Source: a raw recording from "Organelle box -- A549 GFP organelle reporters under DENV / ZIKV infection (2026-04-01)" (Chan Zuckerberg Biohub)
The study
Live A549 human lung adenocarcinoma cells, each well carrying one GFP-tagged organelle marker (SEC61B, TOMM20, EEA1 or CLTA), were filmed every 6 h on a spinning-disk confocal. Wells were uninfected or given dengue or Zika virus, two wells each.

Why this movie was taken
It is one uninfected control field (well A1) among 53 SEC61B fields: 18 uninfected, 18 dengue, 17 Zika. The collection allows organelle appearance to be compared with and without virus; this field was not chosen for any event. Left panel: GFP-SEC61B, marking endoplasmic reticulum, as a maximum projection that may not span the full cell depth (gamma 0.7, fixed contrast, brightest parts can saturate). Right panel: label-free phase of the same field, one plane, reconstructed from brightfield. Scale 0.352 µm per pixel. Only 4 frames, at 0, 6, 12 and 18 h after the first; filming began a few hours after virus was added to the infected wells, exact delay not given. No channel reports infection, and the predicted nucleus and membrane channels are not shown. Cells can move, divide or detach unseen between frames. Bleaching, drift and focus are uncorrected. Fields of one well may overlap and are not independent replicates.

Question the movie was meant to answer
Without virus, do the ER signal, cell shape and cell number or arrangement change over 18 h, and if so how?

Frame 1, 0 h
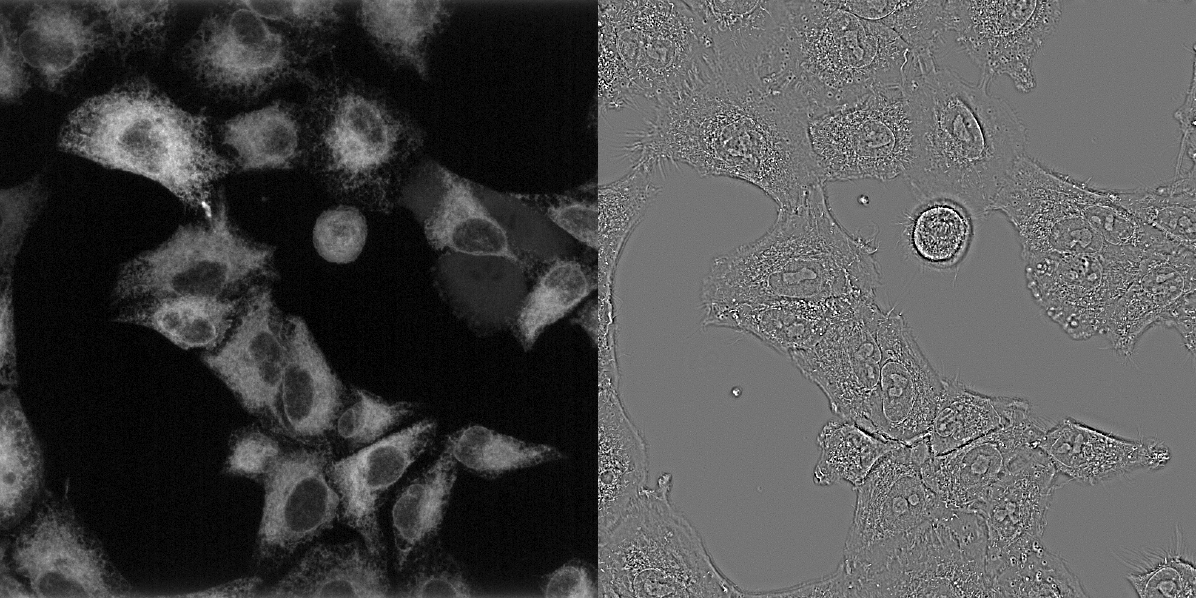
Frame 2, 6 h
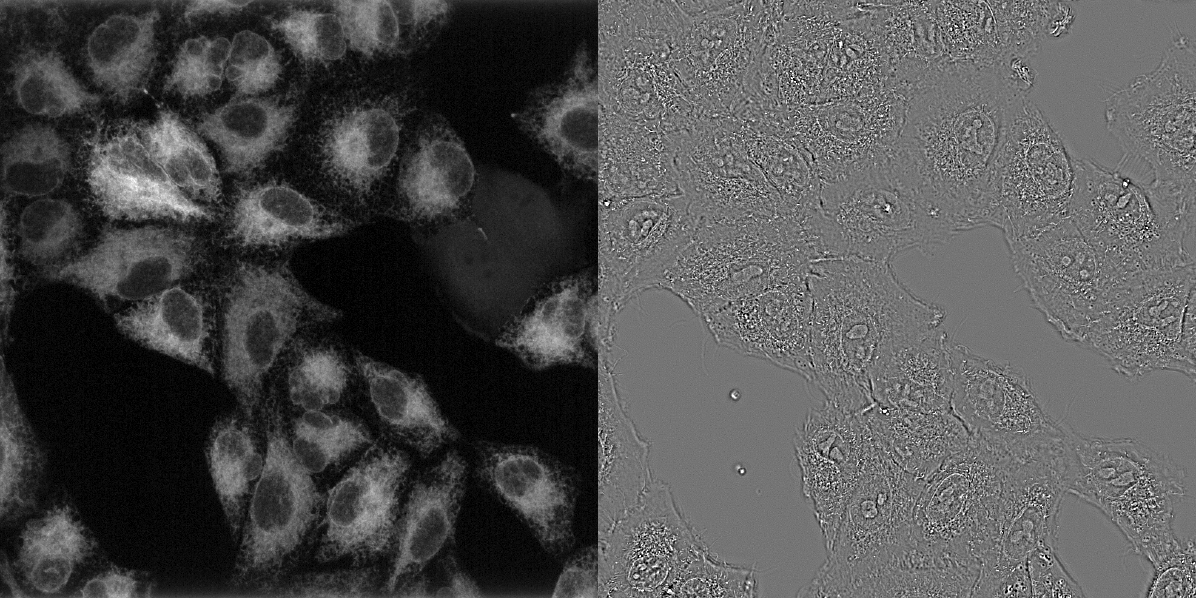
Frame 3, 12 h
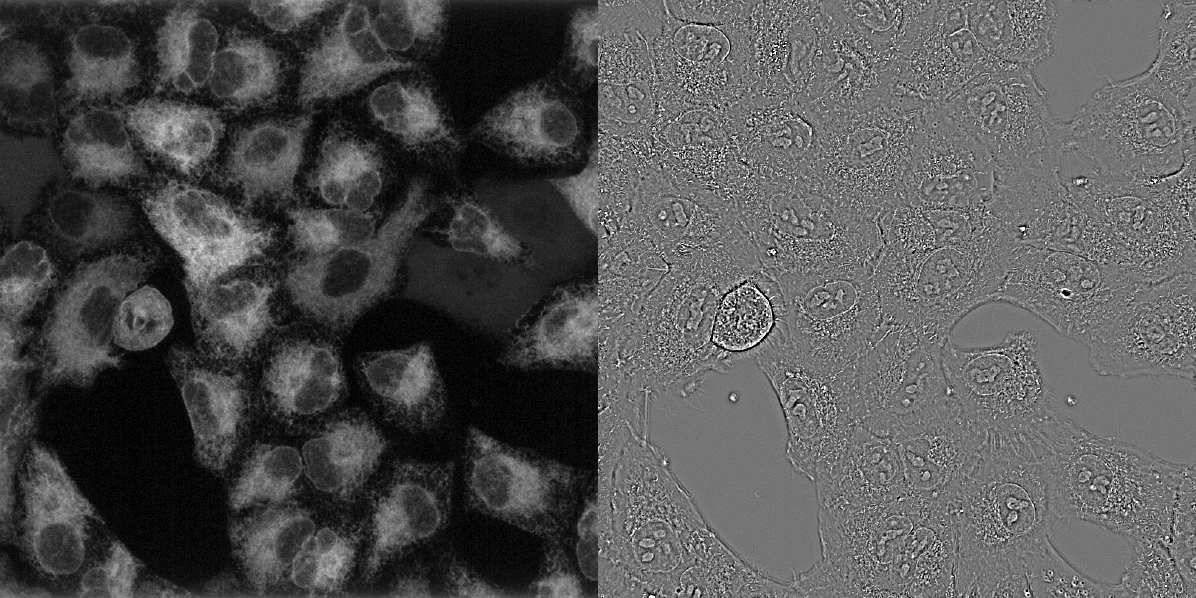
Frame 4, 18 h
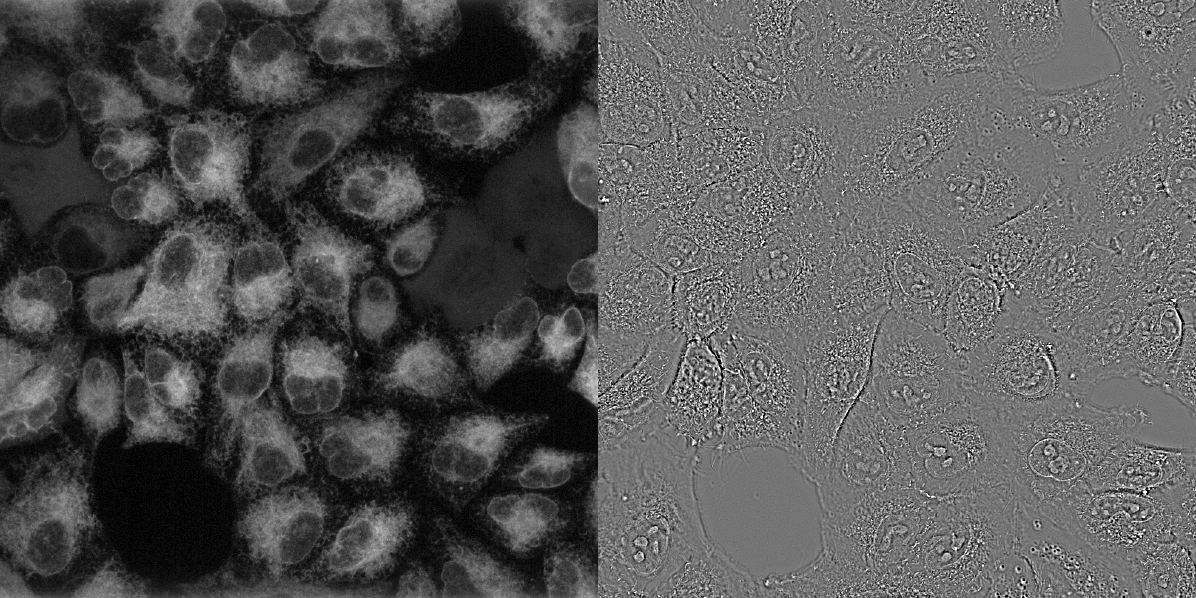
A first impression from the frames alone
Nuclear lobes are arranged around a single dense ER mass. In many uninfected cells the nucleus is not simply irregular. Two or more rounded SEC61B-rimmed lobes lie in an arc or rosette on one side of a compact dense ER zone and bulge away from it. One central cell shows this at 6 h, another at 12 h and several at 18 h. The repeated geometry suggests a common organizer, probably the centrosome with its microtubules, Golgi and ER sheets, that indents the nucleus or around which the nucleus reforms. An exception matters: one 18 h nucleus has its notch on the face away from the dense ER, so simple indentation does not explain every case. Neither centrosome nor Golgi is labelled.

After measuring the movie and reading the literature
Lobed nuclei often curve around dense ER
In four image fields of uninfected A549 lung cancer cells, 49 of 62 nuclei that were split into lobes had their larger hollow on the side where most of the endoplasmic reticulum lies, but what causes this was not tested.

No test in these data can say what shapes these nuclei: DNA, centrosome and Golgi are unlabelled, there is no z-stack or untagged control, and frames are 6 h apart. What can be tested is geometry, and there the first reader is partly right.

Rosettes and arcs of ER-rimmed lobes beside dense ER are visible at 6, 12 and 18 h; at 0 h most nuclei are oval. I traced hand-seeded nuclei and took the ER direction only from signal outside the nuclear hull. At 18 h, 15 of 18 lobed nuclei in this field had more concavity on the ER side. Over four uninfected fields from two wells it was 49 of 62, against 32 of 60 single-lobed nuclei (Fisher p=0.004), and every field leaned the same way. Nuclei traced as one piece gave 25 of 30, so binucleate pairs do not account for it.

Several measurements limit the claim. Thirteen of 62 do not fit. The deepest cleft faces the ER in only 40 of 62, and in 3 of 8 at 6 h. Arc direction from lobe positions alone was 14 of 19, not significant. Without my lobed/single label, nuclear irregularity did not correlate significantly with alignment (p=0.12). Taking the cytoplasm direction from phase, lobed nuclei leaned the same way (41-43 of 62) but no longer differed from single ones (p=0.46). Selection was unblinded.

Could projection have produced it? Possibly in part: ER lying over a nucleus would enlarge an ER-side hollow. It is unlikely to be everything, since notches appear in single-plane phase and ER-side clefts exceed nuclear texture in 55 of 62. Far-side clefts, however, also show raised texture.

The likeliest cause, at about even odds, is that lobes wrap the cell centre, where ER gathers. That is inference from print: in HL-60 cells the centrosomal region is often surrounded by lobes and nocodazole blocks lobulation. Simple space filling is a serious rival, since ER is one-sided around single-lobed nuclei too. Lobes may also form at mitotic exit, as in YB-1-depleted HeLa cells and progerin-expressing cells.

In one field each, 5 of 5 lobed nuclei with Zika and 4 of 6 with dengue leaned toward the ER, too few to compare with controls. Still, a notch beside dense ER occurs without virus and should not by itself be read as infection.

No paper accompanies the record. Left as new is only the counted ER lean in untreated, tagged A549 cells: a new case of a known kind.

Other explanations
1. Space filling: an irregular, off-centre nucleus leaves cytoplasm and ER on its concave side, with no organiser (about 0.35). For: ER is one-sided around single nuclei too (median polarity 0.29 vs 0.34 lobed); phase-based direction does not separate the groups. Against: does not explain why lobes form. Not excluded.
2. Lobes set when the nucleus reforms after mitosis (about 0.35; a mechanism that can coexist with the best explanation). For: YB-1 knockdown HeLa cells, progerin-expressing cells. Untested: no lobed nucleus was followed through division.
3. Maximum projection: dense ER lying over the nucleus makes or enlarges an ER-side hollow (about 0.15 as the main cause; likely a partial contributor). For: weaker contrast with phase direction. Against: notches visible in single-plane phase, cytoplasm-like texture in 55/62 ER-side clefts.
4. Binucleate or overlapping cells (about 0.05 as main cause). For: 32/62 outlines in separate pieces. Against: one-piece outlines alone give 25/30.
5. Effect of the SEC61B tag on nuclear shape: not testable here.

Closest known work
Nearest: PMC516025 (opened, passages). Same: in HL-60 cells the centrosomal region is often surrounded by nuclear lobes; lobulation needs microtubules; dynein-pulling model. Differs: retinoic-acid-differentiated leukaemic cells, fixed. What is left as new: the lean toward dense ER counted in live, untreated, SEC61B-tagged A549 cells.
PMC4350100 (opened, passages): lobulated nuclei at mitotic exit after YB-1 knockdown, reduced by nocodazole. Differs: knockdown, non-centrosomal microtubules.
PMC13327547 (opened, passages): progerin lobulation after mitosis. Differs: progerin.
PMC8534263 (opened, passages): lobulated nuclei in ZO-2 knockdown MDCK cells, linked to microtubule instability. Differs: knockdown.
PMC4852765 (opened, passages): TMEM170A silencing changes ER and nuclear shape. Differs: perturbation.
PMC12863304 (opened, passages): paclitaxel deforms interphase nuclei via SUN2. Differs: drug.
PMC3447744 (not opened; abstract): kidney-shaped nucleus around the HCMV assembly compartment. Differs: viral.
PMC7705455 tried, not available.

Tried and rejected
Deepest-cleft angle alone: weak (40/62; 3/8 at 6 h). Seed-only arc direction: not significant over four fields (14/19). Label-free correlation of solidity with alignment: not significant (p=0.12). Phase direction: leans the same way but does not separate lobed from single (p=0.46). First tracing leaked or under-filled lobes; radii were then capped, though some remain under-filled. Fully projection-made: not favoured, but partial contribution not excluded. Time rise in lobulation: hand counts only, not claimed. One further search was refused, quota used.

